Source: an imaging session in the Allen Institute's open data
# One grating, a ring of responses: visual cortex in a mouse learning to report change

Flash the same horizontal stripes at this mouse and much the same neurons in its primary visual cortex (V1) answer each time. Flash the same vertical stripes and the answering neurons keep being replaced. The replacement is orderly: the patterns of activity form a closed ring, and shallow and deep cells move around it together, in slow drifts and sudden jumps. The likely cause is that the eyes move sideways and slide the stripes across the retina.

That poses a problem for an animal paid to lick when the picture changes, because every few seconds a different set of neurons fires although the screen has not changed. Yet the upper layers, which respond strongly to a real change, hardly react to these jumps, and the mouse largely ignores them. The same hour also shows what the cortex does as water arrives, when the mouse abandons the task, and when it finally sits still.

## The circuit and the task

Signals from the eye reach V1 through the thalamus. They arrive mainly in layer 4 and pass up to layer 2/3, which projects to other cortical areas. Many V1 neurons prefer stripes of one orientation. Those called simple cells also care where the light and dark bars fall, a property known as spatial phase.

The mouse, a 14-week-old female, made the calcium indicator jGCaMP8s in excitatory and inhibitory neurons alike, in a form concentrated in cell bodies. Eight planes, each 400 µm across, were stacked in one column from 38 to 317 µm deep. They were imaged 9.5 times a second and gave 2,770 neurons. I call 77–158 µm upper layer 2/3. I call 277–317 µm the deep planes; they probably lie in layer 4 or at its lower border. Response sizes are given as % ΔF/F, the rise in fluorescence relative to its resting level.

The mouse was head-fixed on a running disc, at the early training stage in which gratings are flashed for 250 ms with 500 ms of grey between them. One grating repeated until the orientation turned by 90°, and a prompt lick then earned water. Each orientation came in two versions, rotated by 180°, which should put the bars in different places. Vertical and horizontal follow the usual convention for the logged angles. No eye or pupil recording was available.

For 34 minutes the mouse did well. It reported 116 of 133 changes (87%), typically in 0.43 s, and licked at 12% of repeats (though at 8 of the 18 that the task scored as sham changes). Then, having drunk about 1.2 ml, it quit, and reported only 7 of the remaining 150. Sixteen other changes came with a free drop of water, five at the start and eleven after it quit.

Three quarters of the neurons responded to a grating, beginning about 50 ms after it appeared: 56% in upper layer 2/3 and 93% in the deep planes. Of 1,061 that reliably preferred one orientation, 704 preferred vertical.

## Vertical stripes move the column around a ring

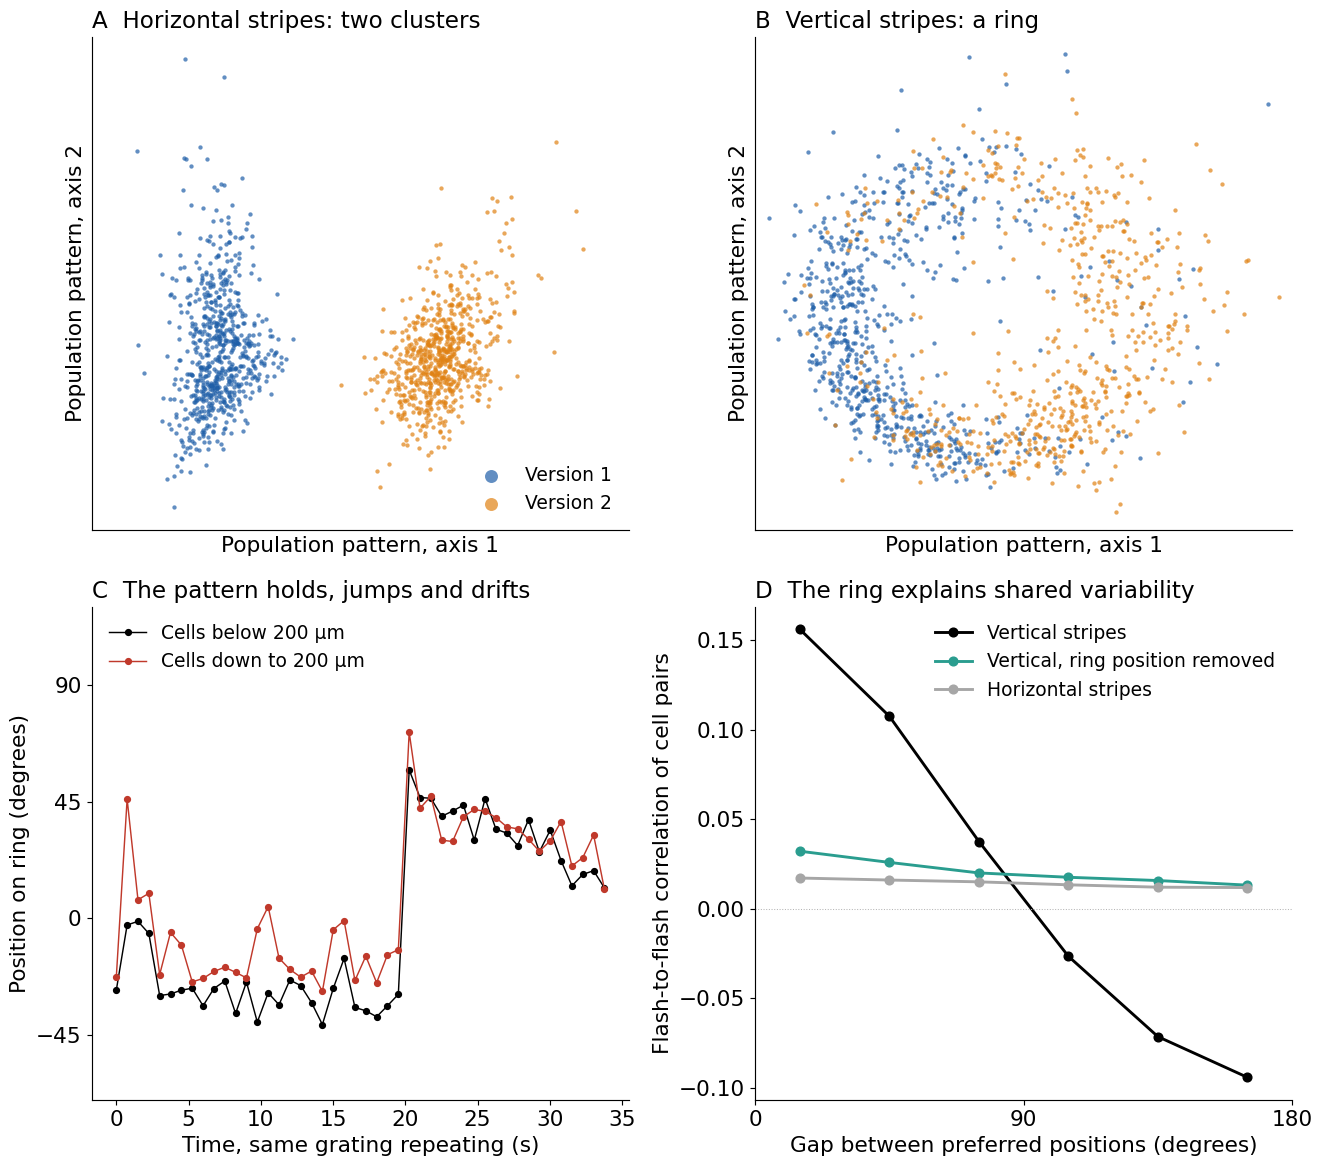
Each dot in panels A and B is the population's response to one flash during running, placed so that similar patterns lie close together. The two horizontal gratings produced two separate clusters. Of the cells preferring horizontal, 87% distinguished the two versions, so this cortex is very sensitive to bar position. The population identified the version on 100% of held-out flashes.

The two vertical gratings spread around a hollow ring and overlapped, and the version could be identified on only 88% of flashes. Just 2% of the 1,372 flashes fell within half the ring's radius of its centre, where an ordinary cloud of noise would put 16%. Cells above and below a depth of about 220 µm, taken separately, gave the same position to within a median of 11° of the ring's 360°.

Individual neurons preferred particular places on the ring. In 792 cells, ring position read from other planes predicted more than 5% of the response variance; with the timing shifted, it did so in none. Such cells made up 44% of the deep planes and 11% of upper layer 2/3, although weaker upper-layer responses account for some of that gap.

Movement around the ring had a sawtooth form (panel C shows one jump). On 12% of repeats, about once in 6.5 s, the pattern jumped by more than 45°, typically by 95°. Of 122 jumps, 103 went the same way. Between jumps the pattern crept the other way, at about 4° per flash. Fast running steadied it: jumps came on 28% of repeats in the slowest third of running and on 4% in the fastest.

The ring accounted for most of the shared variability among these cells (panel D). Pairs preferring the same position fluctuated together, with a correlation of 0.16, and pairs preferring opposite positions fluctuated in opposition, at −0.09. With ring position taken into account, the values fell to 0.03 and 0.01. What look like rival assemblies of neurons are probably cells reporting one hidden variable.

That variable is most likely the phase of the stripes on the retina. Phase is circular, because shifting a grating by one full cycle restores it. Head-fixed mice are known to make rapid eye movements, or saccades, that are mainly horizontal (Current Biology, 2020; PMC7284311). These would shift vertical stripes and leave horizontal ones unchanged. With the stripe spacing published for this task, a typical jump would be at least 7° of gaze, since whole cycles leave no trace. Movement of the brain is a poor alternative, because the same cells varied about 40 times less in the plane of the ring during horizontal flashes.

The eye explanation remains an inference, and three expected signs were imperfect or missing. The two vertical versions were centred 137° apart on the ring, short of exact opposition. The drift undid only about half of the jumps' travel, so some return movements must have gone unseen. Preferred positions also formed no detectable map across the cortical surface.

## Layer 2/3 adapts to orientation, even in cells that were silent

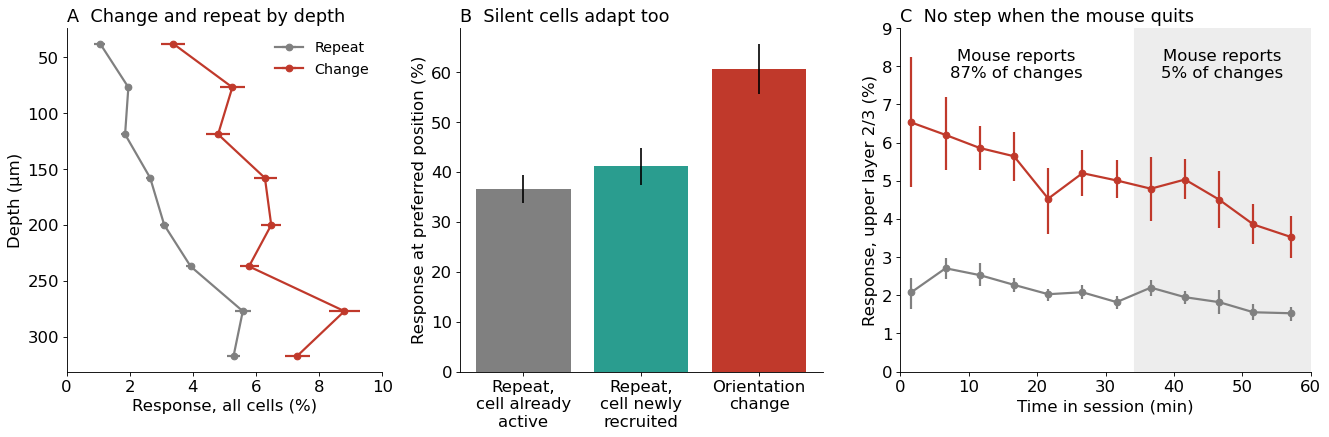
A new orientation evoked more activity than a repeat at every depth (panel A). In upper layer 2/3 the average response rose from 2.2 to 5.5% ΔF/F, a factor of 2.5. In the deep planes it rose from 5.5 to 8.2, a factor of 1.5. The added activity was thus similar across depths, but it stood out far more against the quiet upper layers. The contrast remained among cells with equally large repeat responses (2.2 against 1.4). Adaptation was complete by the second flash.

The simplest explanation would be fatigue: cells that have just fired are tired, and a change recruits fresh ones. The ring offers a natural test, because a jump also recruits fresh cells while orientation stays the same.

Fatigue largely failed the test. After a jump, upper layer 2/3 responded with 2.6% ΔF/F, against 2.3 for a steady vertical repeat and 5.5 for a change to vertical. A jump therefore released about a tenth of the change signal, or a quarter when judged from inferred spiking.

Single cells agreed (panel B). Take 112 strongly position-tuned neurons at depths down to 200 µm, on flashes that landed at their preferred position. When they had already been responding, they rose by 37% ΔF/F. When a jump had just brought the stripes to them, they rose by 41, although their response to the previous flash had been only 0.5. After an orientation change they rose by 61, about half of that advantage coming from a lower starting level. The ordering held at both slow and fast running speeds, and when a jump reached a cell for the first time since the grating began. These cells behaved as if adapted by a stimulus they had barely answered.

The mouse behaved likewise. While working, it licked after 14% of jumps, 12% of steady repeats and 83% of changes to vertical.

One likely mechanism is adaptation pooled across cells that share an orientation but differ in phase, through shared inhibition or weakened recurrent excitation. That would give a change signal tolerant of eye movements, as would an added mismatch signal sent only when orientation changes. Alternatively, the saccade itself may damp the next response: V1 is known to receive a non-visual saccade signal from the pulvinar nucleus of the thalamus (Nature, 2022; PMC9534749). Shifting the stripes on the screen while the eyes are still would test this last idea.

## The change signal outlasts the will to use it

After quitting, the mouse still ran 62% of the time (91% before), at nearly its earlier speed (23 against 24 cm/s). Loss of interest can therefore be separated from loss of locomotion.

V1 showed no matching collapse (panel C above). During running, the upper-layer change response was 5.1% ΔF/F in the ten minutes before quitting and 4.9 in the ten minutes after. Across the whole late period it was still 2.4 times the repeat response. The population pattern that marked changes during work separated ignored changes from repeats with a score of 0.99, where 0.5 is chance and 1 is perfect.

The signal did shrink gradually, from about 6.5 to 3.5% ΔF/F over the hour, and only 61% of the late changes crossed the detection threshold that 92% of the early hits had crossed. But the decline was already under way while the mouse was performing well, and the repeat response shrank too. It does not mark the moment of quitting, although slowly fading motivation could contribute.

One feature shifted before the mouse quit. Cells gave a further burst when the grating disappeared. This peak exceeded the mid-flash level by 0.1% ΔF/F in the first 15 minutes, by 2.3 in the last five minutes of work, and by 2.1 thereafter, with much the same values at matched running speeds. The mouse was changing too: over the working period its false alarms, or licks at repeats, fell steadily from 25% to 5%. Both shifts may reflect slowly falling arousal or thirst, though one session cannot separate those from elapsed time. The decision to stop was probably made outside V1.

## Mistaken licks lack the change signal

If false alarms arose because this part of V1 occasionally signalled a change by mistake, they should carry the change pattern. Only 2 of 170 did. Conversely, the pattern was present on 12 of the 14 changes that the running mouse missed during its working period.

Activity just before a flash barely predicted a false alarm, scoring 0.59, where shuffled data reached 0.56 and running speed alone gave 0.57. Activity during the flash scored 0.70. By then, however, the mouse was already braking, and its speed predicted the lick better still, at 0.76. The errors look like guesses timed to the flash rhythm and generated downstream, although a small sensory contribution is not excluded.

## The column nearly skips the flash after an earned reward

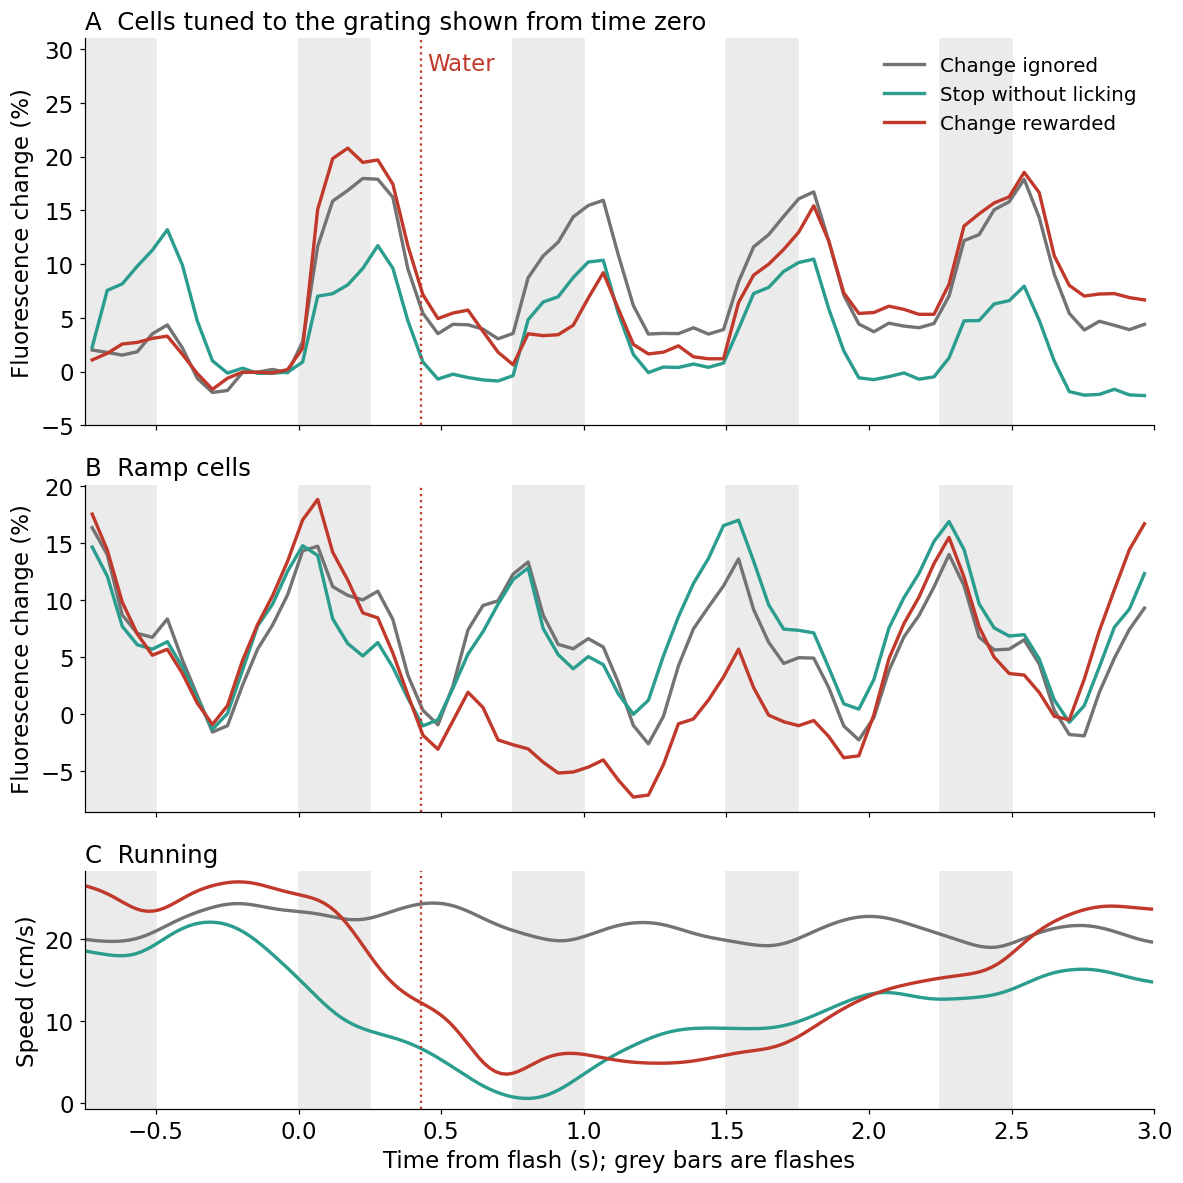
The first flash after a correct lick arrived about 0.3 s after the water, and V1 largely missed it (panel A). Cells tuned to that grating rose by 2.2% ΔF/F from their level just before it, against 8.8 after an ignored change, a loss of three quarters. Over that flash and the following gap, 21% of all neurons were reliably less active than after ignored changes, including 40% of those in the deep planes. Only three neurons were reliably more active. Some vision survived, since orientation could still be read on 88% of these flashes.

The mouse brakes to drink (panel C), but braking does not explain the loss. After stops without licking the response was 7.8, and after a few unrewarded licks with equal slowing it was 9.0. Nor is licking alone enough. One flash later the response had recovered to 9.1, while the mouse was just as slow and still licking, at five licks a second against eight. The dip also followed five of the six late hits made while running, so it is not peculiar to the first half hour.

The five free drops at the start were an exception. The mouse braked and drank, yet the next flash gave a normal 9.2. Those drops were half the size and came 0.3 s earlier, so any interruption may have been weaker or already over.

Something tied to collecting earned water interrupts visual drive for under a second. Tuned cells lost nearly nine tenths of their response in upper layer 2/3 and two thirds in the deep planes, so much of the loss may arise at or before the input to cortex. A blink or squint would do this, and so would brief inhibition of the thalamus. Without a view of the eye, it should not be called a reward signal.

## Some cells climb through the grey gap

During running, about 13% of neurons climbed between flashes, including 42% of those in the deepest plane. Most did not turn down when the grating came.

A group of 111 neurons (4% of all) clearly did (panel B above). They began rising about 0.3 s before each flash, gained about 12% ΔF/F, and turned downward about 40 ms after it appeared. All kept this pattern on flashes not used to find them, and only a fifth preferred an orientation. They were commonest at the two extremes of depth: 5 of 49 cells in layer 1 and 32 of 342 in the deepest plane, against 2–6% in between.

The ramp resembles anticipation, but it did not behave like a plan to lick. It was the same size before false alarms as before correctly ignored repeats (12.1 and 12.4). It did not grow as the wait for a change lengthened, and persisted at 9.9 after the mouse quit. It was uncorrelated with speed while the mouse ran, but at rest it gave way to the echo described below.

The ramp also vanished for one cycle after a reward, falling to 0.7. That silencing occurred on a grey screen, so the interruption after reward affects more than the response to stripes. Unrewarded licks with braking cut the ramp to 5.3, so part of this effect needs no water.

Inhibitory neurons that express the peptide VIP are known to ramp between familiar natural images later in this task (eLife, 2020; PMC7043888). Here, similar dynamics exist at the grating stage. Some of these cells may be VIP neurons, but their identity is unknown. Recovery from suppression by each flash would produce the ramp without any learned sense of timing.

## At rest, the largest response is an echo

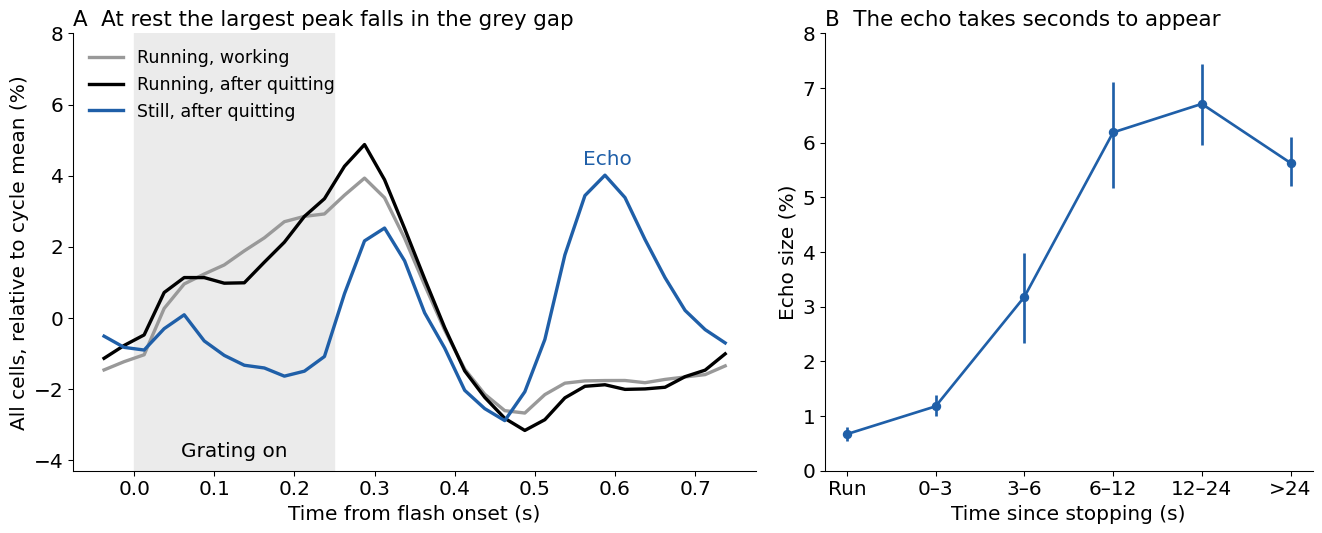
Stillness changed the circuit far more than quitting did. When the mouse rested, the sustained response to the grating collapsed, and the population's largest peak came 0.59 s after flash onset, with the screen grey (panel A). This echo rose 5.5% ΔF/F from the preceding trough, against 0.7 during running in the same part of the session. At rest, 58% of grating-responsive cells had their peak in the grey gap; during running, fewer than 2% did.

The echo appeared at every depth and in all ten late rests longer than ten seconds. It was twice as large in cell bodies as in the surrounding tissue. Its size depended little on what had been shown: cells preferring horizontal echoed equally after vertical and horizontal gratings (6.1 and 5.8). Meanwhile the orientation-specific part of the flash response fell by about 60%, although the population still identified orientation on 99% of flashes.

The echo did not switch on when the legs stopped (panel B). It measured 1.2 in the first three seconds, 3.2 in the next three, and 6.2 between six and twelve seconds. The only long pause during work, early and full of licking, had no echo. Both facts point to a slow fall in arousal, perhaps as acetylcholine or noradrenaline wanes.

The echo followed the burst at grating offset by about 0.3 s, with a trough between them. This matches one cycle of the 3–5 Hz rhythm that visual stimuli can trigger in mouse V1, which is strengthened by familiarity and accompanied by weaker responses (Journal of Neuroscience, 2021; PMC8018737). My guess is that the offset burst recruits inhibition, from which thalamus and cortex rebound together. The work discussed in that paper found the rhythm larger in still mice, but present in moving and aroused mice too. The near absence of the echo during running in this animal is a sharper dependence on state than those reports would predict.

